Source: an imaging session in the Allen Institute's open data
# Noradrenaline axons and motor cortex while a mouse fails to improve at a one-neuron task

This mouse showed no learning in this session. It was asked to bring a water spout to its mouth by activating one neuron in its motor cortex. It succeeded easily for two minutes, and the task was made harder. It then managed about seven trials in ten for twelve minutes, before failing almost completely at the end. Among the cortical neurons ran noradrenergic axons from the locus coeruleus, labelled in a second colour, so the session shows what the brainstem's arousal system was telling the cortex as this happened.

The axons did two separable things. They gave a half-second burst when a trial began, as strong at the end of the session as at the start. They also carried slow swings that grew as the session wore on, and a scattered fifth of the cortical neurons rose and fell closely with them. The fast response to the outside world held up while the state of the circuit changed beneath it.

## The circuit and the task

The locus coeruleus is a small brainstem nucleus that supplies the cortex with noradrenaline. Other work shows that its cortical axons follow pupil size and movement, sharing a common signal over millimetres (Collins and colleagues, eLife, 2023). They also respond to sensory prediction errors and can promote plasticity (Jordan and Keller, eLife, 2023). That makes them a candidate for telling motor cortex which of its recent activity mattered.

The mouse was a female of nearly four months. Her cortical neurons carried the red calcium indicator jRGECO1a. A virus aimed at the locus coeruleus put the green indicator jGCaMP8s into the axons of noradrenergic cells. One plane of primary motor cortex, about 555 µm across, was imaged 19 times a second for 17 minutes of task. The depth was not recorded, although this task normally uses layer 2/3.

Each trial began with the spout pulling away, followed 0.18 s later by a tone. While one chosen cell, the conditioned neuron, was brighter than a fixed threshold, the spout stepped closer, and the brighter the cell, the faster the steps came. Nine steps brought it to the rewarded position. If it arrived within ten seconds, a lick released water. The mouse succeeded on 62 of 90 trials.

The cortical results concern 87 neurons with measurable activity. The axonal signal is pooled from about 90 small patches crossed by green fibres, and is given as a percentage of its running average. It describes the axons as a group. Inert fluorescent specks in the same tissue show what brain movement alone would produce.

## The conditioned neuron grew quieter

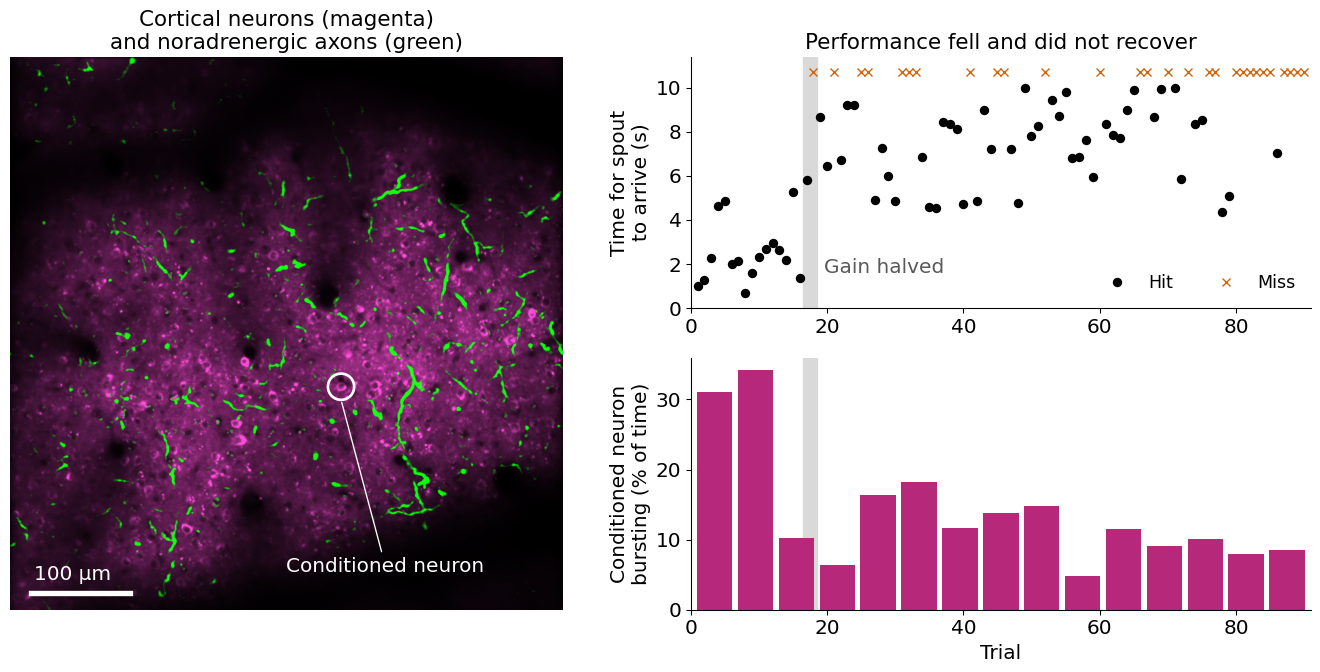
The first 16 trials were all hits, and the spout arrived in a median of 2.2 s. Between trials 16 and 19 the gain from neuron to spout was roughly halved. After that, 45 of 72 trials were hits, with a median arrival time of 7.7 s. Success held at 72% up to trial 79, but only one of the last eleven trials succeeded.

Mice in this task usually raise the conditioned neuron's activity within tens of trials (Daie and colleagues, bioRxiv preprint, 2026). This cell went the other way. It was bursting, meaning more than 50% above its baseline brightness, for 18% of the time during rest before the task. That rose to 27% in the first 16 trials and fell to 10% after the gain change. Its drop in average activity was among the three largest of the 87 neurons, while the typical neuron barely changed. The cell was also fairly quiet in trials 13 to 16, but it had dipped as low before, so it is unclear whether the harder rule started the decline.

The bursts still mattered. After the gain change they occurred in 38 of 45 hits and only 11 of 27 misses. But the threshold lay so near the cell's resting brightness that small flickers also crossed it, and two thirds of spout steps had no burst in the preceding second. Those flickers are probably mostly measurement noise, with some single spikes.

One plausible reason for the lack of learning is that this feedback taught little. The spout crept forward even without bursts, and covered seven of its nine steps on a typical miss.

The final collapse was probably partly optical. Over the harder trials the cell's baseline dimmed by about 8%, as did the inert specks, while the threshold stayed fixed. A rough replay of the cell's activity without that dimming gives about two more steps per trial, enough for around half of the last eleven to succeed.

## The axons announced trials to the very end

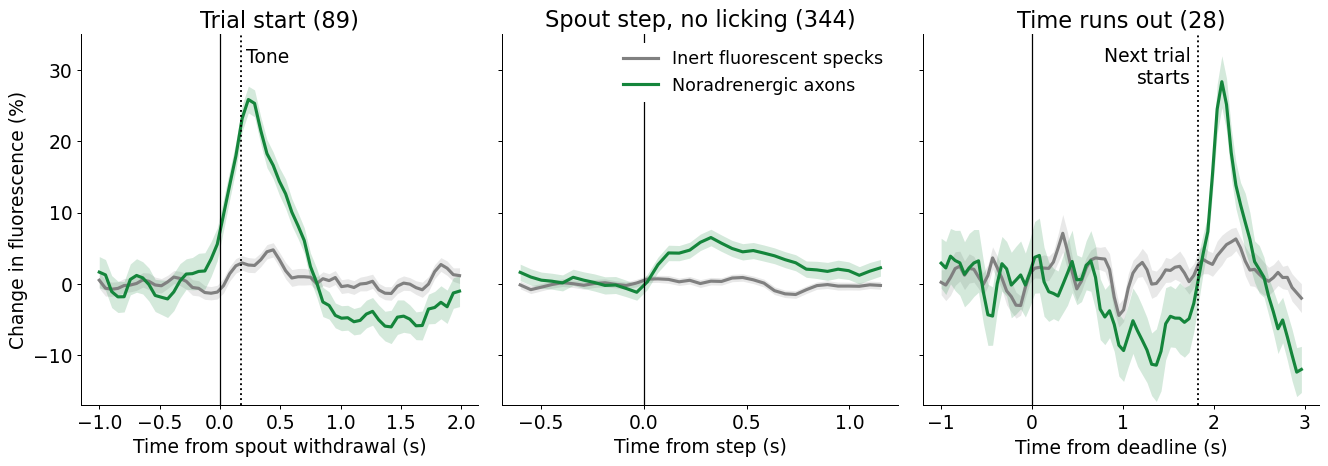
The sharpest axonal event came at the start of a trial. Fluorescence peaked more than 25% above its prior level roughly a quarter of a second after the spout began to withdraw, and the burst lasted about half a second. Averaged over that half second, the rise was 22%, against about 3% in the inert specks. It was detectable as an increase on 85% of trials. Sixteen of the 87 cortical neurons were excited at the same moment.

The burst reached half its height about 0.1 s after withdrawal, before the tone sounded. Timing is good to only about 0.05 s, but this points to the noise or touch of the moving spout as the first trigger. The tone may add to the peak.

The burst did not habituate. It measured 21%, 22% and 22% across successive thirds of the trials. On 13 failed trials in which the mouse never touched the spout, it was 27%. Its size did not predict whether the coming trial would succeed. It was somewhat larger after a miss than after a hit, 26% against 20%, but that difference was within chance.

Failure itself drew no detectable response. When the ten seconds ran out, the axons changed by 0 ± 3%. No signal marked that deadline, and the axons, if anything, sagged until the spout withdrew 1.8 s later. The simplest account is a sensory alerting pathway that drives the locus coeruleus whenever something abrupt happens near the face. These axons gave no sign of an internal timer for failure.

## The axons registered the spout's small steps

Under the harder rule the spout advanced about once a second, often when neither the neuron nor the mouse had done anything obvious. After 344 steps with no licking nearby, the axons rose by 5 ± 1% within half a second, about a quarter of the trial-start response. The rise began abruptly at the step. Including steps made during licking gave the same average, and about 3% remained after allowing for licks, brain movement and the conditioned neuron's own activity.

The inert specks did not change. Nor did the axons rise on 81 occasions when the neuron crossed its threshold but no step followed, which points to the spout's movement as the trigger. Only one of the 87 cortical neurons responded reliably to the steps made without licking.

The response depended on what came before. When the conditioned neuron had not burst in the preceding second, the axons sat about 7% below their average and a step lifted them by 8%, against 1% at arbitrary quiet moments. After a burst they were already above average, and a step added nothing. The axons may be answering the sound or touch of the step, or following a whisker twitch that it provokes.

Either way, the apparatus appears to link the brightness of one cortical cell, through the spout and the senses, to noradrenergic input around that same cell. Such a loop could in principle mark useful activity for strengthening. Here the axons answered steps that no burst had earned, which would have made them a poor teacher. That last point is a guess.

## Axons and cortex rose together before the tongue arrived

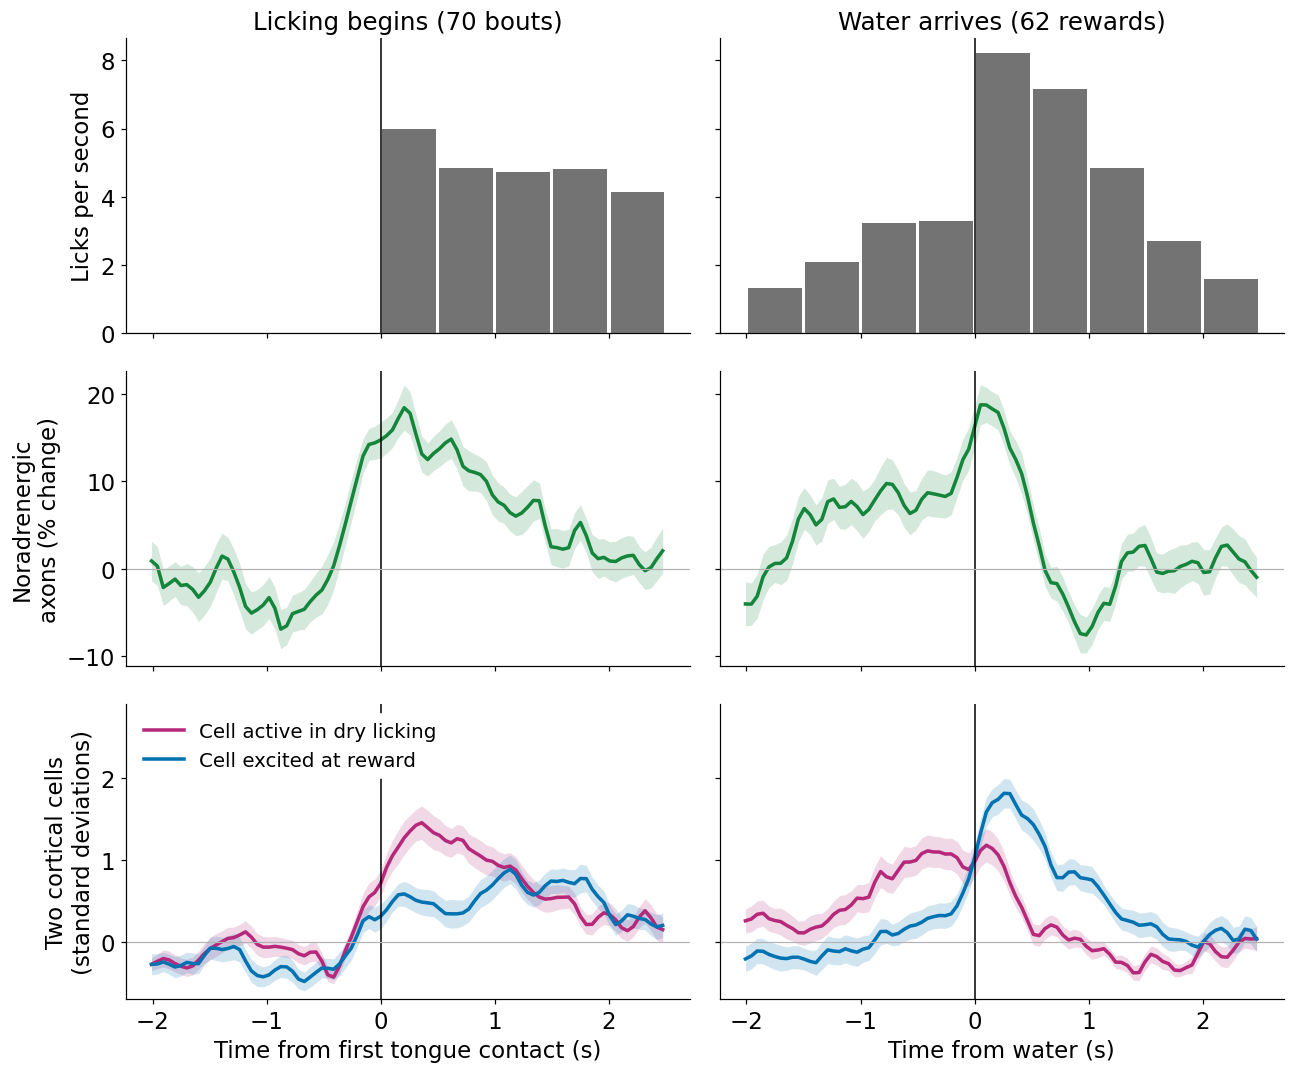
The mouse rarely waited for the spout to finish its journey. On 58 of 62 hits her tongue touched it before it reached the rewarded position. First contact usually came after the sixth or seventh step and never before the fifth, so the spout probably came within reach about then, and any licks at the air went unrecorded. The early contacts were dry, which separates the act of licking from the receipt of water.

Across 70 bouts that began before any water, the axons rose by 17%, little of it explained by the spout's steps. They reached half their peak 0.25 s before the first tongue contact, with an uncertainty of about 0.1 s. The rise was just as large, 18%, in the 15 bouts on trials that were never rewarded. In cortex, 28 neurons were excited at the start of licking and two were suppressed. Twelve were already active in the 0.3 s before contact. A stricter allowance for light from the surrounding tissue leaves at least 21 excited and six early.

Neither side measurably led. The early cortical cells reached half their peak within about 0.1 s of the axons. The brain itself also began to shift slightly about 0.3 s before contact, a sign that the body was already moving. The early activity therefore probably accompanies the launch of the movement, and there was no long preparatory ramp in these averages.

In other studies, locus coeruleus neurons fire just before an action and scale with its effort (reviewed by Breton-Provencher, Drummond and Sur, Frontiers in Neural Circuits, 2021). A shared command reaching both brainstem and motor cortex would explain the near-simultaneous rise seen here.

## The axons fell during drinking while licking sped up

Around the moment of reward the axons rose by a further 9%. This is weak evidence for a reward signal. The rise began before the valve opened, close to the spout's final step. When the mouse had already been licking for more than a second, it was under 7% and not distinguishable from chance.

What followed was much clearer. During sustained dry licking the axons ran 11% above their average. During drinking, 0.5 to 1.5 s after the water, they ran 3% below it. Yet the tongue was working faster, at 6.4 licks a second against 5.1. The gap remained when licks were compared at the same time into a bout, so it does not simply reflect a response wearing off. It also remained for dry licks made while the spout stood still. The inert specks showed no such difference.

The cortex mostly quietened too. About a second after water, 13 neurons had fallen below their pre-reward level and four had risen. Twelve neurons distinguished dry licking from drinking, and eight of these preferred dry licking. The two most striking ran nearly a standard deviation above their mean during dry licks and returned to it during drinking. The figure shows one of them beside one of the few cells excited at reward.

Thus the axons, and a handful of motor cortical cells, follow the attempt to get water more closely than they follow the rhythm of the tongue. Locus coeruleus firing also falls when rats reach a reward site (Xiang and colleagues, Scientific Reports, 2019). Consumption may actively inhibit the nucleus. Alternatively, stretching for a distant spout takes more effort than lapping at a near one, and the signal may reflect that effort. This session cannot separate the two.

## A scattered ensemble moved with the axons

Although noradrenergic fibres crossed the whole field, the neurons did not follow them equally. Nineteen of the 87 formed an ensemble that rose and fell together, identified from cortical activity alone. On a timescale of about a second, their average correlated with the axons at 0.59. The typical member correlated at 0.33, and the typical non-member at 0.04. The boundary was not sharp: members tended to have clearer signals, and some twenty other cells followed the axons more weakly. About one neuron in ten ran weakly but reliably opposite to them.

Fifteen of the 19 members were excited at the start of licking, but contact with the spout does not account for the coupling. Away from recorded licks and trial starts, the correlation was still 0.55. It was 0.56 using only axon patches more than 25 µm from any member, which argues against light leaking between the two colours.

The ensemble had no territory. Its members lay an average of 234 µm apart, against 232 µm for randomly chosen cells. Among all neurons, correlation fell from 0.08 for pairs within 50 µm to 0.04 for pairs beyond 400 µm. Even that slope vanished with a stricter allowance for surrounding tissue. The axons were similarly indifferent to distance: distant patches were about as alike as close ones, and the two halves of the field correlated at 0.69.

The conditioned neuron was loosely attached to this ensemble, correlating with it at 0.40 and with the axons at 0.26. Its closest partner, a member 34 µm away, was as tightly coupled to it during rest as during the task, at about 0.7. The spout was therefore reading part of a network that existed before the task began.

At the other extreme, 36 neurons, or 41%, showed no reliable relation to trial starts, licking or water. Many were faint, but 14 were among the cells with the clearest signals. These neurons were active at their own times and were nearly independent of each other and of the axons.

A widespread input with such unequal partners suggests that membership depends on each cell's connections or receptors. It does not show that noradrenaline drives the ensemble. The neurons lagged the axons by at most 0.15 s, which the slower red indicator could explain. Common input related to movement or arousal is at least as likely.

## Late in the session, the circuit began to alternate

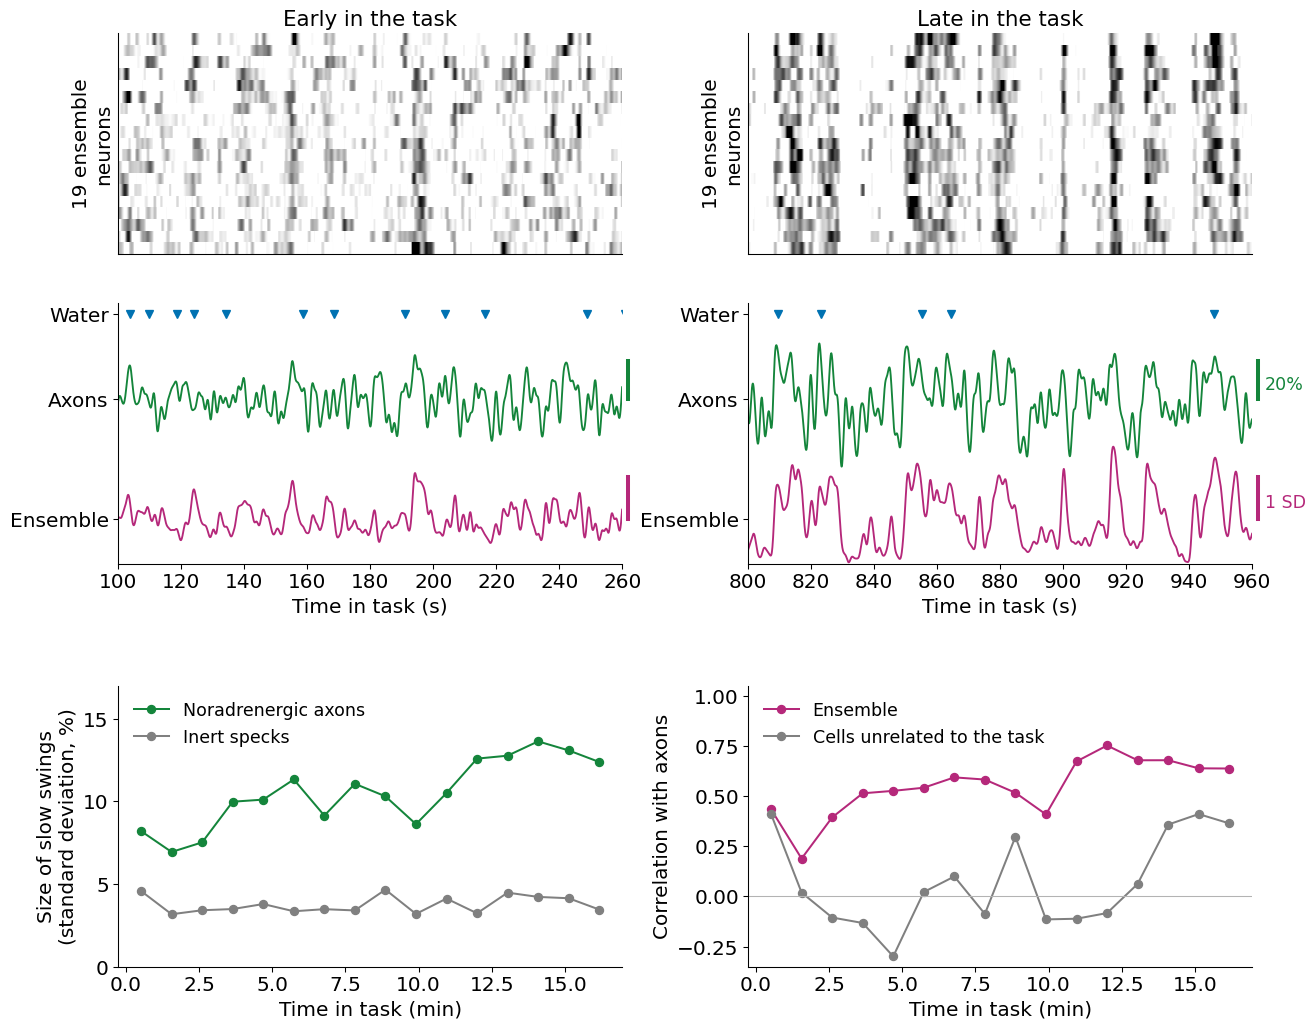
Early in the task, the ensemble flickered more or less continuously. Late in the task it alternated between collective episodes, lasting from a few seconds to about twenty, and stretches of near silence. The axons rose and sank with it.

From the first to the last third of the session, the slow swings of the axons grew from a standard deviation of 8.8% to 12.8%, while those of the inert specks stayed just under 4%. The correlation between axons and ensemble climbed from 0.42 to 0.68. The average correlation between ensemble members rose from 0.27 to 0.49, whereas among the remaining cells it stayed near 0.03. In the final minutes even the task-unrelated cells appeared, as a group, to follow the axons, but part of that could be traced to light from the surrounding tissue.

Part of the change reflects licking becoming more episodic. With the contributions of licks, rewards, trial starts and brain movement removed, the coupling still rose, though by less, from 0.40 to 0.55. It also rose, from 0.37 to 0.65, for an ensemble chosen using only the first half of the session.

The change was only loosely tied to performance. The hit rate was 80%, 82% and 41% across the three thirds. But the axons' swings had already reached full size in trials 67 to 79, when 62% were still hits, and grew no further during the final run of misses.

Late hits tended to coincide with the active episodes. In the last 31 trials the axons ran about 7.5 percentage points higher during hits than during misses without a lick. That comparison includes the licking itself, however. Across the harder trials, neither the axons nor the ensemble predicted the outcome from the two seconds before a trial began.

One reading is that the mouse drifted from steady engagement into alternating rest and effort. She had not given up: in the last 24 trials she licked on 13 of the 16 in which the spout made at least seven steps. When arousal is steady, it contributes little shared variation. When it swings, every cell sensitive to it swings too, and correlations rise without any synapse having to change. Satiety, fatigue and longer waits for water could each produce this, and all advance together with time. No pupil or body measurements were available to confirm the state.

## What this session adds

In this one mouse, noradrenergic input to motor cortex marked abrupt movements of the spout and the animal's attempts to reach it. It dropped during drinking and gave no detectable response to an unsignalled failure. A scattered minority of neurons closely shared its slow fluctuations, increasingly so as the session wore on.

Two cautions follow for the biology of learning. A brisk noradrenergic response to the start of a trial did not mean that the trial would succeed, or that the conditioned neuron would improve. And an ensemble of cortical neurons became markedly more synchronous during a session with no sign of learning. Whether a mouse that learns shows a different noradrenergic signal is a question for other sessions.

